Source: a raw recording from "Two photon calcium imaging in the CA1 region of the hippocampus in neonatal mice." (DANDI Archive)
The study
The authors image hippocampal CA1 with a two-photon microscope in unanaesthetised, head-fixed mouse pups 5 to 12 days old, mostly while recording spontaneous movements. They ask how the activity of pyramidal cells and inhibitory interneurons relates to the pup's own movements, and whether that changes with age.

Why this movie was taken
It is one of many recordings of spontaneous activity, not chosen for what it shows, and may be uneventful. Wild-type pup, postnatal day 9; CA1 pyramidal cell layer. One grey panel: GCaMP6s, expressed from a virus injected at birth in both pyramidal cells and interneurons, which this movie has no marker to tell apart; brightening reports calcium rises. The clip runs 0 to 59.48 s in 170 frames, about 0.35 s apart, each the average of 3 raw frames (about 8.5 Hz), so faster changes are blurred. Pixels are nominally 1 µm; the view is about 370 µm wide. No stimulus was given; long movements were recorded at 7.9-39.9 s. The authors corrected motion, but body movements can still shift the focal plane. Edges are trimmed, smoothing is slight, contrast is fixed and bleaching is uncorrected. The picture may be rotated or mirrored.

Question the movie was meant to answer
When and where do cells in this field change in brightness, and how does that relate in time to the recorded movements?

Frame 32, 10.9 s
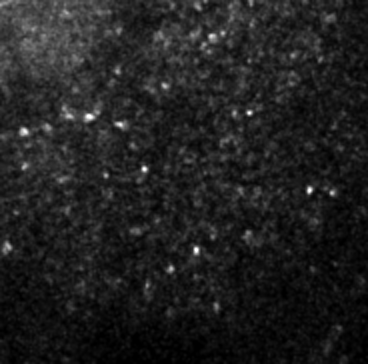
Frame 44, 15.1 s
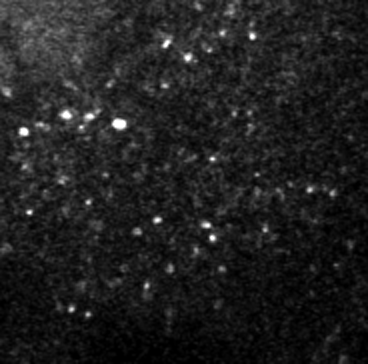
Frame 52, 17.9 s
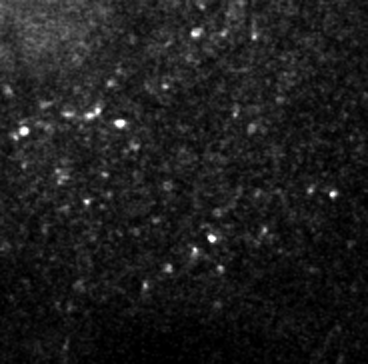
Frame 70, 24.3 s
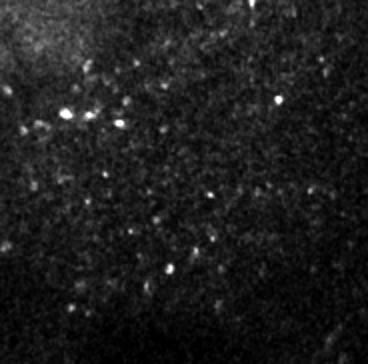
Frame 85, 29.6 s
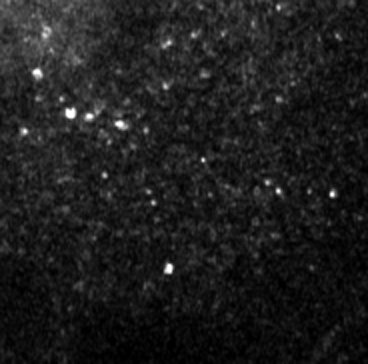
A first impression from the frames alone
Two activity modes: a sparse sustained set during movement, broad short transients at rest. Frames show: during much of the listed movement the same twenty or so spots stay lit over a dim background. In the events at 1.4-7, 44-50 and 57-59.5 s, many weak and ring-shaped cells flash briefly and the background brightens. Several set members, such as the far-side pair and parts of the lower row, are not conspicuous at the rest-event peaks. Inference: movement may engage a different population, perhaps interneurons, while internal bursts recruit pyramidal cells. Against this, a process at the field edge is visible over much the same period, so part of the set may be tissue brought into focus by a sustained change of posture.

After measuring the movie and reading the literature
Some cells stay lit during one long movement
In a nine-day-old mouse pup, about 60 hippocampal spots stayed bright for at least 8 seconds during one long movement while broad brief flashes happened at rest, but 36 of those 60 also joined the rest flashes, so they do not form a separate group.

Not run, because the data lack them: a test of cell type, a direct measure of axial shift, and a second movement of this length. Claims below concern one movement in one movie.

The observation holds. Of 503 regions, 60 have an unbroken run of 8 s or more in the movement, and 37 are active for at least 60% of it, against about 16 for independently shifted traces. Broad events at 1.4-7, 44-50 and 57-59.5 s light more cells at once (22.5% vs 15.9%), and the named far-side and lower-row spots are quiet in nearly all of them. But 203 other regions flash briefly in movement, most plateaus end near 25-30 s, and long-run occupancy is not tied to the movement beyond chance (p = 0.165). Frame averaging cannot make such long runs, though it may fuse repeated transients.

Focus can explain only part. The set mean follows an edge process (r = 0.88) and correction jitter peaks at 8-29 s. Yet the edge trace explains half the variance within movement in only 3 of 58 members; 22 of 60 are still lit at 31-36.5 s, when the background matches the still periods. Members have their own peaks. I infer calcium activity for most; a coordinated subgroup may be partly focal.

The two-population reading is not supported. 36 of 60 members join a rest event. Among regions detectable from movement alone, overlap is 17, 25 and 14 against 18.5, 19.4 and 13.8 expected. All ten threshold comparisons lean toward avoidance but none is significant, and a matched comparison at p = 0.017 faded on rematching (median p 0.14).

The same-pup movie rec_15974700 shows overlapping tissue. Movement preference does not carry over (rho = -0.002, n = 222). Of 23 well-matched members, 7 fire in a movement, 11 only outside and 5 not at all; none has an 8 s run. Against my reading, that movie's own two short movements share 80 cells against 55 expected, and its runs of 6 s or more favour movement (p = 0.012). These recurrent cells do not prefer the main movement (p = 0.78), but a movement population is not excluded, least of all one needing long movement. Three other movies show no link; the fourth is not testable.

The source paper already separates movement-activated interneurons from inhibited pyramidal cells at P10-12, and adult GABA cells active for whole locomotion periods, and in synchronous events too, are in print. What is left is one P9 example with an overlap count.

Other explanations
1. Sustained axial or posture shift: about 20% for part of the set, under 10% for all. For: set mean follows the edge process (r = 0.88; 0.75 within movement); frame-to-frame jitter of noise anisotropy, which I read as fluctuating sub-pixel correction, is 0.166 at 8-29 s vs about 0.05 at rest; background match is lowest at 14-25 s (0.77); a subgroup (286,146), (190,309), (251,196), (238,212), (220,157), (285,82) rises together (r 0.48-0.91); quick fluctuations of members correlate weakly but above null (0.064 vs max 0.023); (85,165), lit in lulls, is dimmer in movement (144 to 96). Against: masked in-plane shift zero, static contrast slope 0.95-1.04, and the match also falls in rest events (0.81-0.84). The edge process may be a calcium-active dendrite: its quick fluctuations correlate 0.16 on average with members. Axial shift itself was not measured.
2. Dedicated movement population, perhaps interneurons: about 15%. For: plateau look, quiet named members, 80 vs 55.2 recurrence in rec_15974700. Against: chance overlap with rest events, no carry-over between recordings. Only about 5 s 'unclassified' movements were available, so a class needing long wake movement is not excluded.
3. Slow drift of active cells unrelated to movement: about 20%, overlapping the best explanation. For: p = 0.165, plateaus ending about 10-14 s before the label ends, adjacent windows sharing cells. Against: 26 of 60 onsets fall at 8-12 s, just after movement onset.

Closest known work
Nearest: PMC9363116 (opened), same dataset; different movement response of interneurons and pyramidal cells after P9, averaged at movement onset; here no cell type, one long bout.
PMC7486410 (opened): adult CA1 early-born GABA cells, 9/9 recruited in locomotion, mostly for the whole period, 8/9 also in synchronous events. Same sustained form with rest-event overlap; marked cells, adult. It also says locomotion-activated interneurons are usually not active in sharp-wave ripples and vice versa, the reader's idea in adults.
PMC7438055 (opened, passages): in their hippocampal recordings most interneurons show a higher signal followed by a plateau; no movement link in the passages read.
PMC6428725 (opened, passages): adult oriens/alveus interneurons, larger somatic calcium in locomotion.
PMC9762703 (opened, passages): P11 CA1 activity patterns recur least, recruitment more random; movement causes z-drift, discarded there.
Left as new: only a P9 example with a cell-by-cell overlap count, in one bout, cell type unknown.

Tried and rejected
Rejected: in-plane misregistration (zero shift with ROIs masked; the 0.3-0.5 px in a check came from unmasked active cells); whole-set focus shift; saturation (0.03% of pixels at 255) and duplicate frames (none). The amplitude-matched p = 0.017 did not hold up under rematching. The expected counts from all 503 ROIs were replaced by those from 279 movement-detected ROIs. Mapping control: mapped positions active in 0.55 of cases vs 0.33 +- 0.02 at random offsets, so mapping is real but imperfect. Cell type from shape was not attempted.

